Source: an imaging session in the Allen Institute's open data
# One flash, three beats: inhibitory neurons in the visual cortex of a mouse that still guesses

A striped pattern appears for a quarter of a second and vanishes. In the resting mouse described here, the inhibitory neurons of primary visual cortex, taken together, answer that one event three times. They rise briefly when the pattern appears and more strongly as it ends. They rise once more in the middle of the blank that follows, when nothing happens on the screen. The beats are a quarter of a second apart, and most of the population keeps the same time.

The pause after the first beat is where the circuit proves most flexible. Running fills it. So does a change in the pattern, which is the event the mouse is paid to notice. Even a wrong guess is preceded by a little extra activity there. The opening response of the deeper cells stays about the same at rest and in running, while what follows it depends on the animal's state.

## The cells and the task

Inhibitory interneurons control when, and how strongly, the excitatory cells of cortex fire. Other work divides them into a few families. Parvalbumin cells inhibit cell bodies and follow local excitation closely. Somatostatin cells inhibit dendrites. VIP cells mainly inhibit other interneurons. Layer 1, just under the surface, has its own interneurons, which sit among axons arriving from distant brain areas.

In this five-month-old male mouse, inhibitory neurons of all families carried the calcium indicator jGCaMP8s, so the families cannot be told apart. The Allen Institute imaged eight depths of one 400 µm patch for an hour, about 11 times a second. Of the 489 cells considered here, 248 are "upper" cells at 32–148 µm and 241 are "deeper" cells at 194–306 µm. Together they span roughly layers 1 to 3. Response sizes are percentages of a cell's baseline fluorescence.

The mouse was at an early stage of learning a change-detection task. A grating flashed for 0.25 s every 0.75 s, 4,797 times in all. On 104 occasions it turned by 90°, and a prompt lick then earned water. Licking too early postponed the change. The mouse stood on a wheel. It rested (under 2 cm/s) during 62% of flashes and ran (over 5 cm/s) during 16%. All measurements below come from this one session.

## 1. At rest, the population answers each flash three times

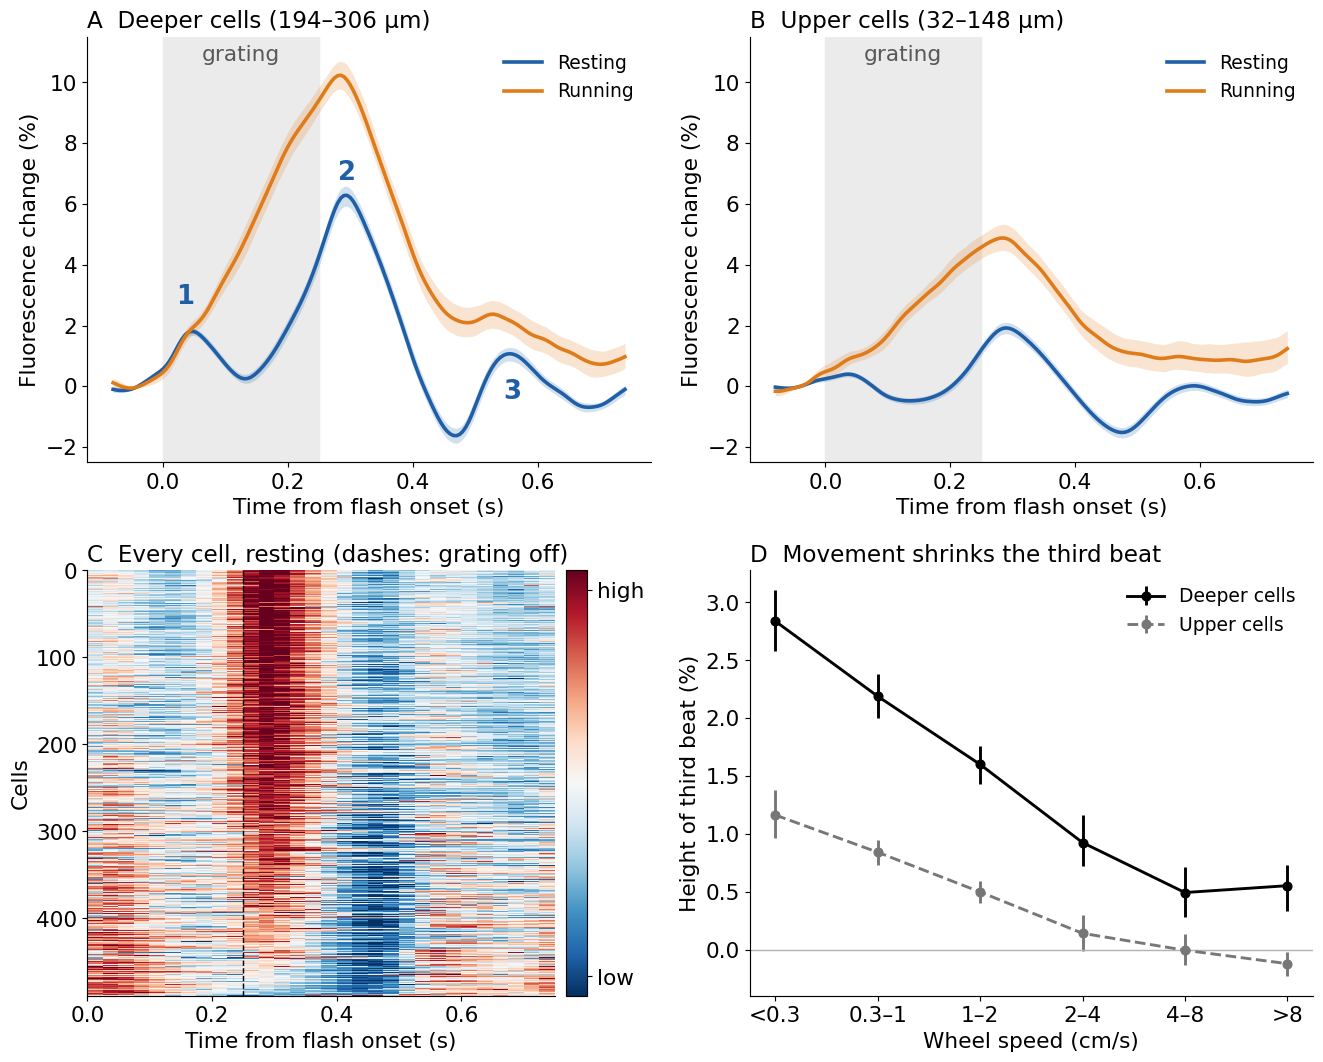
In the deeper cells, the three beats peaked about 0.05, 0.30 and 0.56 s after a repeated grating appeared, a rhythm close to 4 Hz (panel A). These times probably all read a few hundredths of a second early, since activity starts almost with the flash. The first beat was small, at 1.7%, and barely present in the upper cells (panel B). Activity then sagged while the grating was still on the screen, and 62% of all cells showed this pause. The second beat reached 6.1%. Three quarters of the cells had their maximum here, in the tenth of a second after the grating disappeared (panel C). This beat is probably in part a response to the disappearance, but it began to climb about 0.1 s before the grating went off.

The population then dropped 1.5% below its pre-flash level and rebounded. This third beat stood 2.1% above the troughs on either side. It was reliable in 307 cells (63%), while only 19 did the opposite, and no cell showed it when flash times were scrambled. About a third of the cells reliably showed all three beats. The third appeared at every depth, in every ten-minute stretch of the hour, and when the wheel was motionless and the mouse was not licking. The surrounding mesh of inhibitory axons and dendrites carried the same rhythm. With that background light subtracted in full, 213 cell bodies still showed the third beat.

Mouse visual cortex is known to ring at about this rate. Visual stimuli can set off 3–5 Hz oscillations that reduce responsiveness (Einstein and colleagues, 2017), and such rhythms have been tied to the loop between cortex and thalamus (Nestvogel and McCormick, 2022). Familiar gratings evoke oscillations near 5 Hz (Gao, Lim and Chubykin, 2021). The likely mechanism here is a brief withdrawal of excitation followed by a rebound, inherited by many interneurons at once. A shared input would explain why so few cells move against the rest, although the background light makes cells look more alike than they are.

The evidence stops short of showing a free-running oscillator. The flash lasts exactly one period of a 4 Hz rhythm, and the flash cycle lasts exactly three, so the task may be pushing the circuit in time, like a swing. Fluctuations that were not locked to the flashes had only a weak bump near 4 Hz. A single rebound after each disappearance would also explain the third beat.

## 2. Running changes the shape of the response

Running raised the average level of 438 cells (90%) and lowered it in 11. The median rise was 17%, but the range was wide: a tenth of the cells gained about 2% or less and a tenth gained 57% or more. Each cell's gain was a stable trait, correlating at 0.93 between the two halves of the session. Broad recruitment of interneurons by running is well known (Pakan and colleagues, 2016).

The more striking effect was on timing. In the deeper cells, the opening rise barely changed, at 1.9% against 1.7%. But the pause vanished, and these cells climbed steadily through the flash to a peak of 10.1%. In 153 cells, the same grating that produced a mid-flash fall at rest produced a mid-flash rise during running. No cell switched the other way.

The third beat nearly disappeared. It was detectable in 20 cells during running, against about 206 for an equal number of resting flashes. It shrank gradually with movement, from 2.8% on an almost motionless wheel to 0.5% above 4 cm/s (panel D). Even fidgeting weakened it. Saturation of the indicator is an unlikely explanation, since 40 deeper cells whose average level hardly changed with running also lost more than half of their third beat.

The probable cause is the shift of thalamus and cortex into a steadily depolarised state during movement, which favours sustained firing over pauses and rebounds. Arousal and locomotion cannot be separated here. There is also a behavioural complication: the running mouse braked after flashes, slowing on average from about 12 to 7 cm/s by 0.35 s. The late part of the running response may therefore include a motor signal.

## 3. The flash favours deeper cells, while running reaches all depths

At rest, the main beat of the typical cell was under 2% at each of the four upper depths and 5.3–6.5% at each of the four deeper ones. With background light subtracted in full, only the typical deeper cell still rose above its pre-flash level. The median effect of running, by contrast, was 17% in both groups. An upper interneuron's calcium level thus moves about ten times more with running than with a repeated flash. For a deeper interneuron the ratio is about three. Both ratios would probably be smaller for firing, because calcium builds up during sustained activity.

Among the deeper cells, those most lifted by running tended to have the weakest flash responses (rank correlation −0.40). The 65 cells that running lifted by more than 50% were twice as common in the top three depths as below, making up 20% against 10% of cells.

This fits the known anatomy, in which visual input rises from layer 4 while VIP and layer 1 cells near the surface are strongly influenced by behavioural state. Assigning these cells to families remains a guess. The sharpness of the step also deserves caution, because the upper and deeper depths formed the two halves of the microscope's paired imaging planes. The equal running effects argue against a simple difference in sensitivity.

## 4. A changed grating fills the pause, whether or not the mouse reports it

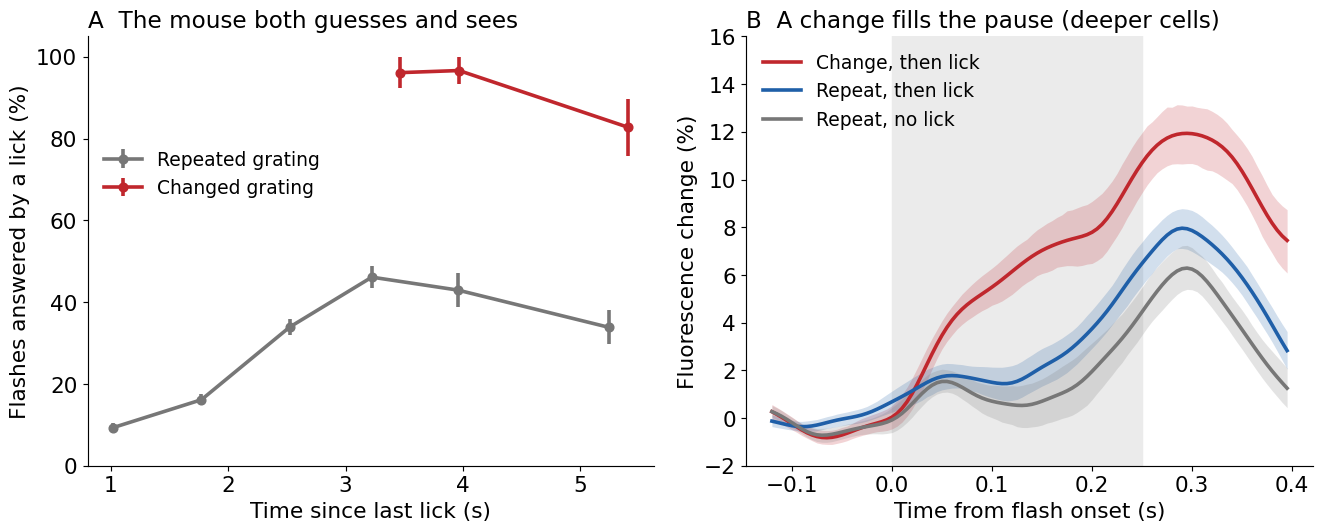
The mouse caught 91 of the 99 changes that required a response, but it also spoiled 88% of its trials by licking early. It produced 779 bouts of licking away from any change, typically two licks each and about 3.6 s apart. These guesses followed a loose clock. The chance of licking at a repeated grating rose from 9% a second after the previous lick to 46% after about three seconds (panel A). Guessing on that schedule would have caught 40% of the changes, whereas the mouse caught 92%. It also answered changes faster than it guessed, in 0.41 s against 0.51 s.

The guesses provide a useful comparison, since they contain a lick without a change. Between 0.1 and 0.2 s after a changed grating appeared, the deeper cells were up by 6.8% (panel B). For repeated gratings at matched running speed and waiting time, the figure was 2.2% if the mouse went on to lick and 0.9% if it did not. A change drove 136 cells (28%) harder than a guess did, and drove only one cell less. The difference held for both directions of rotation and when the mouse had been nearly still beforehand. It arose at least 0.2 s before the typical lick.

This early signal appears to belong to the stimulus. It was also present on the seven missed changes that could be compared, at 10%. Those few trials came with more running, but repeats at similar speeds gave only 3.5%. Its size did not predict reaction time (rank correlation 0.12).

The simplest mechanism is release from adaptation. The mouse's impatience kept each orientation repeating for a median of 26 s, so a change would recruit rested excitatory cells, and interneurons pooling their output would follow. Any such adaptation must settle within seconds, because the response was no larger after long runs of one grating than after short ones. Parvalbumin cells are plausible carriers, since they disengage from familiar gratings and reactivate for novel ones over days of exposure (Hayden and colleagues, 2021). Nothing here requires the circuit to compute surprise.

## 5. Interneurons at every depth stir just before a guess

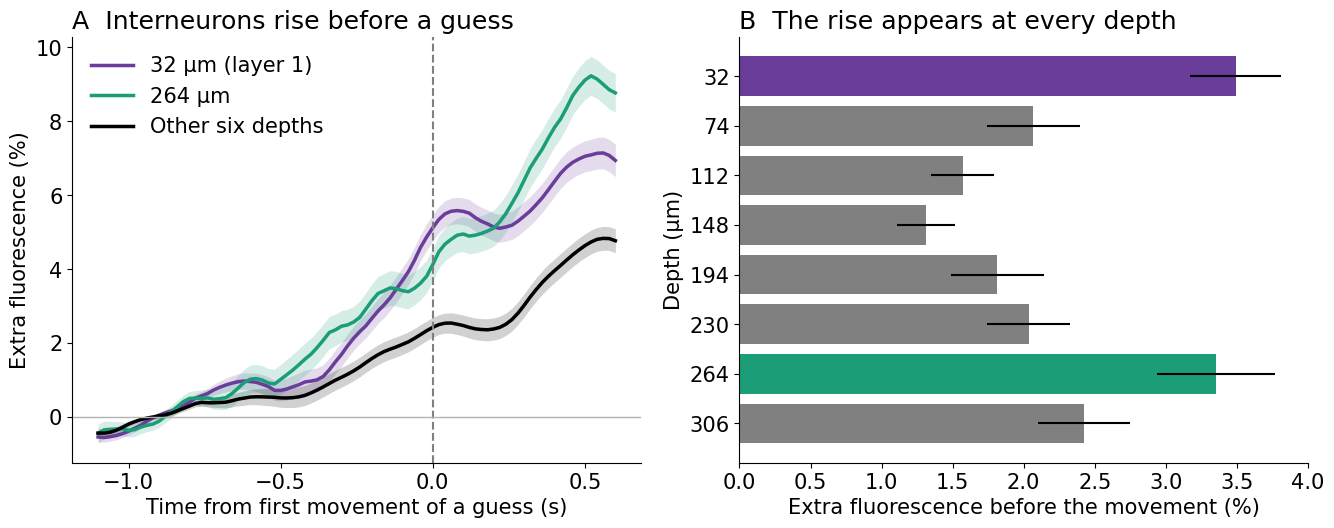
A guess involved more than the tongue. In 382 guesses made from stillness, the wheel usually twitched first, a median of 0.17 s before the lick. The interneurons were earlier still. Compared with the same moment after flashes that the mouse let pass, their activity was climbing by about 0.3 s before the first detectable movement (panel A).

In the last quarter of a second before that movement, 158 cells (32%) were reliably raised and two were lowered. The average excess was small, at about 2%. It appeared at every depth and did not fall smoothly from the surface down (panel B). It was 3.5% in layer 1, at 32 µm, but just as large at 264 µm (3.4%), against 1.3–2.4% elsewhere. At each of these two depths, about half of the cells took part.

Before the flash itself, the cells revealed little that behaviour did not. Given one flash that drew a guess and one that did not, the mouse's recent licking and movement, together with elapsed time, identified the right one 74% of the time, where chance is 50%. Adding the interneurons' activity from before the flash improved this by about one percentage point at most, on trials not used for fitting.

A rising signal of arousal or motor preparation would explain the late climb. One possible route is layer 1, a main target of long-range, top-down input, whose interneurons can impose prolonged inhibition on the dendrites of excitatory cells (Abs and colleagues, 2018). The signal is not confined there, however, and nothing suggests that these cells make the decision. Whisking or changes of posture that did not turn the wheel could also have come first.

## 6. The population's calcium retains the grating through the blank

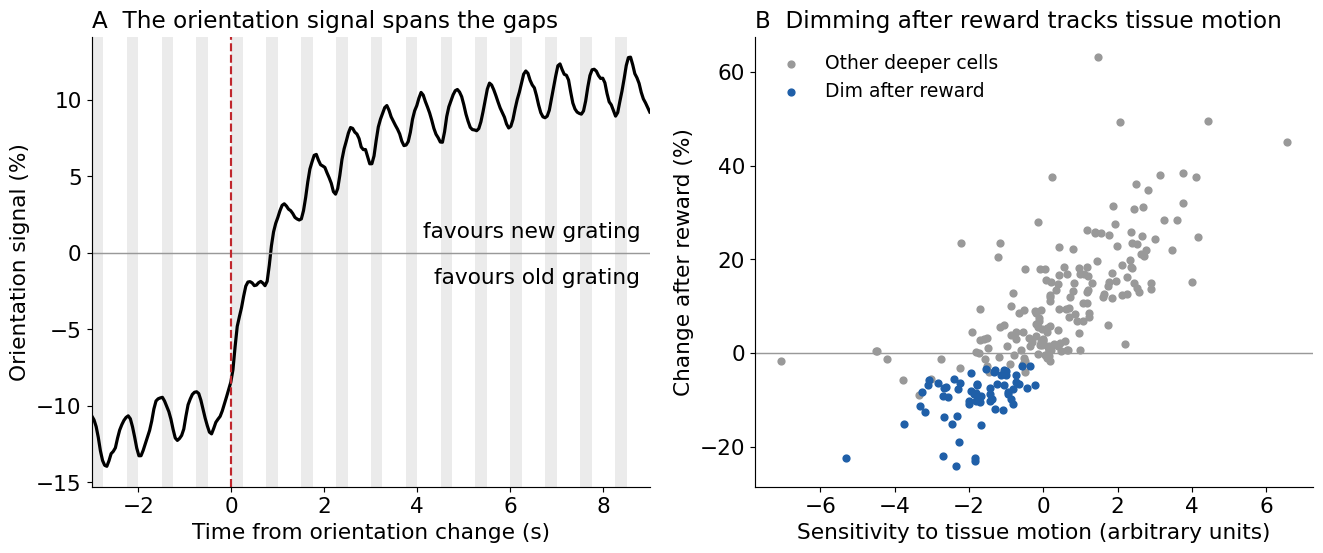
Although the cells share their timing, they differ in what they prefer. About 0.4 s after a grating had vanished, 230 cells (47%) still sat at different levels for the two orientations, by a median of 7%. The difference was four fifths as large as at the peak of the response. It was independent of running speed and slow drift, and was essentially absent from the surrounding mesh of fibres, where opposite preferences presumably cancel.

Once a grating had repeated several times, a single snapshot of the population during the blank identified its orientation 99.8% of the time, in stretches of the session not used for fitting. The 43 shallowest cells alone managed 96%. The population also distinguished gratings turned by 180°, with 90% and 99% accuracy for the two pairs. These have the same orientation, so the cells probably register where the light and dark bars fall.

The signal turned over slowly (panel A, where grey bars mark flashes). In the blank after the first changed flash, it identified the new orientation only 29% of the time. That rose to 65%, 85% and 95% over the next three flashes. The mouse had typically licked while this slow signal still favoured the old grating. The cells themselves were not slow to respond: the fresh rise caused by the very first changed flash identified the new orientation 94% of the time.

A trace that bridges the blank is what the task requires, but this need not be a memory held in firing. The signal stepped with each flash and sagged between flashes, as calcium would if it accumulated and cleared over a second or two. The firm conclusion is that nearly half of these interneurons have a consistent orientation bias, probably inherited from the excitatory cells that feed them.

## 7. Most apparent silencing by reward is probably tissue motion

After 55 rewards earned from rest, 259 cells brightened and 82 dimmed, the latter by 8% on average. The dimming lasted about two seconds and was concentrated among the deeper cells. It looked like a distinct class of reward-suppressed interneurons.

However, cells also flicker from frame to frame when the mouse moves, some brighter and some darker, as expected if the brain shifts through the plane of focus. The shift is inferred from this flicker and was not measured directly. Among deeper cells, this sensitivity to motion predicted the response to reward with a rank correlation of 0.82 (panel B above). Flicker at the licking rhythm of nearly 7 Hz predicted it too, at 0.70. With the motion pattern removed, the average dimming of the 82 cells disappeared, although 21 of them still dimmed reliably.

The longer bouts of dry licking did not dim these cells, but they typically held only about six licks, against 23 in a bout of drinking. The displacement may need sustained licking, and some true suppression may remain. The overall brightening needs no reward signal either: the population rose by 5% after rewards and by 8% during 28 of these unrewarded bouts.

The earlier findings pass the same test. Sensitivity to motion was almost unrelated to a cell's third beat, its running gain or its early change response (correlations of 0.04, 0.07 and 0.13). The rise before a guess survived removal of the motion pattern.

## What this suggests about the circuit

In this mouse, the interneurons of the upper visual cortex combine a shared time course with individual preferences. Cells differ in their favoured grating and in how much running lifts them, yet most pause and rebound together. Any excitatory cell they contact probably receives inhibition in pulses while the animal rests, and as one continuous swell while it runs or sees something new.

One guess is that the pause marks the moment when local recurrent excitation either takes hold or fails. Adaptation would make it fail, while arousal or a fresh stimulus would sustain it. Whether training created the three-beat response cannot be learned from one day. Varying the length of the flash, or leaving one out, would show whether the quarter-second rhythm belongs to the circuit or to the task.

